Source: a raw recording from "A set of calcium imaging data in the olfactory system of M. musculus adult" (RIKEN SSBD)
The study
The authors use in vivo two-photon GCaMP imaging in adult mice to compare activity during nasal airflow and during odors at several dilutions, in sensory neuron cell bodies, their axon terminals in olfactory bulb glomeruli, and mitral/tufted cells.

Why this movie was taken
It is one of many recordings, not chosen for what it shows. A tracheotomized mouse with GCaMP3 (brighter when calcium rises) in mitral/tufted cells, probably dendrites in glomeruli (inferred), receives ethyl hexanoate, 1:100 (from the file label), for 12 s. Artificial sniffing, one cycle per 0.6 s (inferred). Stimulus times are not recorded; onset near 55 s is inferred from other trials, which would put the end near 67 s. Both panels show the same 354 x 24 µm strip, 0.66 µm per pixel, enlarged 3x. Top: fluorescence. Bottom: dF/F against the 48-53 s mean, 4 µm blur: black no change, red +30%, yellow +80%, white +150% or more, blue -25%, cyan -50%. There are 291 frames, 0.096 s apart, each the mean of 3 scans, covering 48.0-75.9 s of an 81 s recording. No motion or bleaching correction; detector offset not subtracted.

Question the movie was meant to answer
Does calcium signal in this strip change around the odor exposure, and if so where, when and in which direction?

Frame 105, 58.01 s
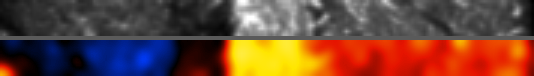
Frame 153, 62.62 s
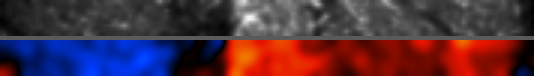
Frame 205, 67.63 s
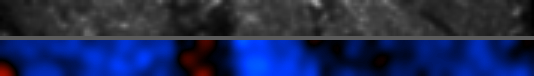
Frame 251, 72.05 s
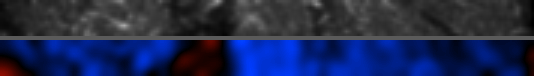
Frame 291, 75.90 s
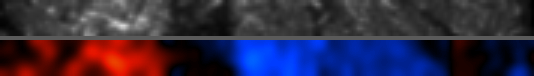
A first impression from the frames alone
Delayed excitation above baseline starting about 5 s after odor end, in the territory that was silenced. Seen: GCaMP3 starts to ease near 71.5–72 s, crosses zero around 73.5 s and reaches about +20–27% near 75.6 s, while the odor-excited neighbour is still 10–27% below baseline. The movie stops before the end of the rise. The earlier notes report the same event in three repeats. Inference: release from inhibition with rebound, recovery of sensory axons with extra airflow drive, or slow odor clearance passing back through an excitatory concentration range. In the last case, receptors blocked by high odor would fire again as the level falls, but the 5 s delay at low fluorescence after the neighbour's offset makes this less simple.

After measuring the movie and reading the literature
Silenced smell-center area rebounds seconds after odor ends
At one site in one mouse's olfactory bulb, in 4 of 4 trials, an area that fired briefly and then fell silent during a strong 12-second odor stayed silent for about 4.5 seconds after its neighbor's response collapsed, then brightened to above its starting level while its neighbors stayed dim.

What cannot be tested comes first: there is no blank, no other dilution or duration, and stimulus times are inferred. Four trials come from one site in one animal.

Glomeruli are the bulb's receptor-specific modules. In this strip the left territory responds first at odor onset, about 0.1 s before the middle one and 0.2-0.35 s before the right ones, in 4 of 4 trials. It exceeds +150%, collapses within about 2 s, and then sits below baseline while its neighbors stay excited and sniff-locked.

The reported late event is real. After the neighbors' response ends near 67 s, the left stays at -24 to -28%. From 71.5-72 s it climbs at 10-13% per second to +26% in this trial and +14 to +17% in the three repeats, against a baseline SD near 2%. The rise begins about 4.5 s after the neighbor's fall, but the crossing above baseline comes about 7 s after it. The excerpt ends during the rise.

It is local: the gap stays near zero and the middle and right territories are 6-28% below baseline; the narrow far-left edge also rises. It spans over 90% of the territory and all brightness classes. In 4 of 4 trials the sniff rhythm is at noise level in the silence and returns with the rise, to about half or more of its earlier size, while the gap's rhythm never changes. A focus change would not readily do this. Averaging, smoothing or offset cannot create it, although the offset biases the percentages. Weaker points are that the rise is largest in the brightest pixels in two trials and that the late map matches the onset map poorly in two.

The cause is untested. Release from the visible neighbor fits badly: the left partly regained rhythm late in the odor, while the neighbor was active, and lost it when odor stopped. The same fact counts against a plain receptor block lifting as odor clears. I favor recovery of a sensitive input after strong adaptation or block, with residual odor or airflow drive (40%), over a slow central rebound (35%); the margin is small. The rise tracks onset (r 0.87-0.97), but onsets differ by less than one sniff, so a fixed-clock event is not rejected.

The nearest paper opened, PMC13066794, already describes inverted OFF activity and rebound in mouse glomeruli; PMC11908152 describes sensitive glomeruli that respond less at high concentration. What remains is the silent delay with sniff locking lost and regained, at one glomerulus. The likely source paper could not be read and may plot these traces.

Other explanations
1. Central rebound or odor afterimage (bulb inhibition, intrinsic rebound, cortical feedback), about 35%. For: mouse glomeruli show OFF activity inverted relative to ON (PMC13066794). Against: 4.5 s of rhythm-free silence is long for simple rebound. Not separable from the favored account here.
2. Release from inhibition by the imaged middle neighbor alone, about 5%. Against: the left partly recovers while the neighbor is still about +65% (63-66.5 s), falls when the neighbor stops, and rises 4.5 s later with little change in the neighbor. Unseen glomeruli are not excluded.
3. Slow depth drift, about 5%. Against: all brightness quartiles rise, lateral position is stable, gap flat, neighbors not rising, rhythm returns with the rise, texture correlation with baseline 0.85-0.92, and the bright process is also lit in the first 0.35 s of odor. For: the rise is strongest in the brightest quartile in trials 12 and 13, and the late change map matches the onset map only weakly in trials 14 and 15 (r 0.36). No z-stack, so a minor depth part is not excluded.
4. Fixed-clock or slow spontaneous event, about 15%. Breakpoint minus onset is 16.3-16.8 s and tracks onset (r 0.87-0.97, n=4), but onset varies only 0.47 s, less than one 0.6 s sniff, so clock-locking cannot be rejected. A stop of the airflow is made unlikely by the unchanged gap rhythm, if that rhythm reflects the pump.

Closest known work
NEAREST: PMC13066794 (opened, passages). Two-photon imaging of mitral/tufted dendrites in awake mouse glomeruli; ON and OFF patterns are anticorrelated and persist for seconds, and it names rebound excitation of glomeruli after suppression. Same: a suppressed glomerulus becomes active after odor while excited ones go below baseline. Left as new, at one site: initial strong excitation of the same glomerulus, then about 4.5 s of post-odor silence with sniff locking at noise, then locking and brightness returning together. Differs: awake, other odors, 5 s pulses in the passages read. 
PMC11908152 (opened, passages): more sensitive mitral/tufted glomeruli often respond less at higher concentration. Differs: a smaller response during odor, stated not to be rapid adaptation; no post-odor overshoot in the passages read.
PMC6397952 (opened, passages): some mitral/tufted cells respond to concentration decrements; single-sniff scale.
PMC4585128 (opened, passages): habituation after 30 s odor attributed to sensory neuron adaptation, lasting minutes; reduced responses, no overshoot.
PMC5890244 (opened, passages): sister cells with concentration-dependent excitation and inhibition. PMC7335155 (opened, passages): antagonism in sensory neurons; no rebound in the passages read. 
Patterson 2013 PNAS (odor afterimage) and Inagaki 2020 Cell Rep (sensory neuron inhibition) are references; not opened.

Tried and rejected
Bright-process-only effect: rejected, +11 to +23% without it. Spill-over from the middle neighbor: rejected, it is dim then and the gap is flat. Lateral drift: rejected. Depth drift: disfavored, dimmest quartile also rises +14 to +21%. Airflow stopping during the silence: disfavored, gap rhythm unchanged; but that rhythm could be motion or out-of-focus signal rather than calcium. Inverted-phase firing: not seen, left leads middle by about 40 degrees. Odor- versus clock-locked: unresolved. First slope analysis stopped on a code error, rerun. Raw-data handling: averaging 3 scans into 0.096 s frames, smoothing and an unsubtracted offset cannot make a 4 s rise in one territory only; the offset changes the percentage, not the sign; fixed contrast could hide very dark values. The excerpt cuts off 76-81 s, so peak and end are unknown.

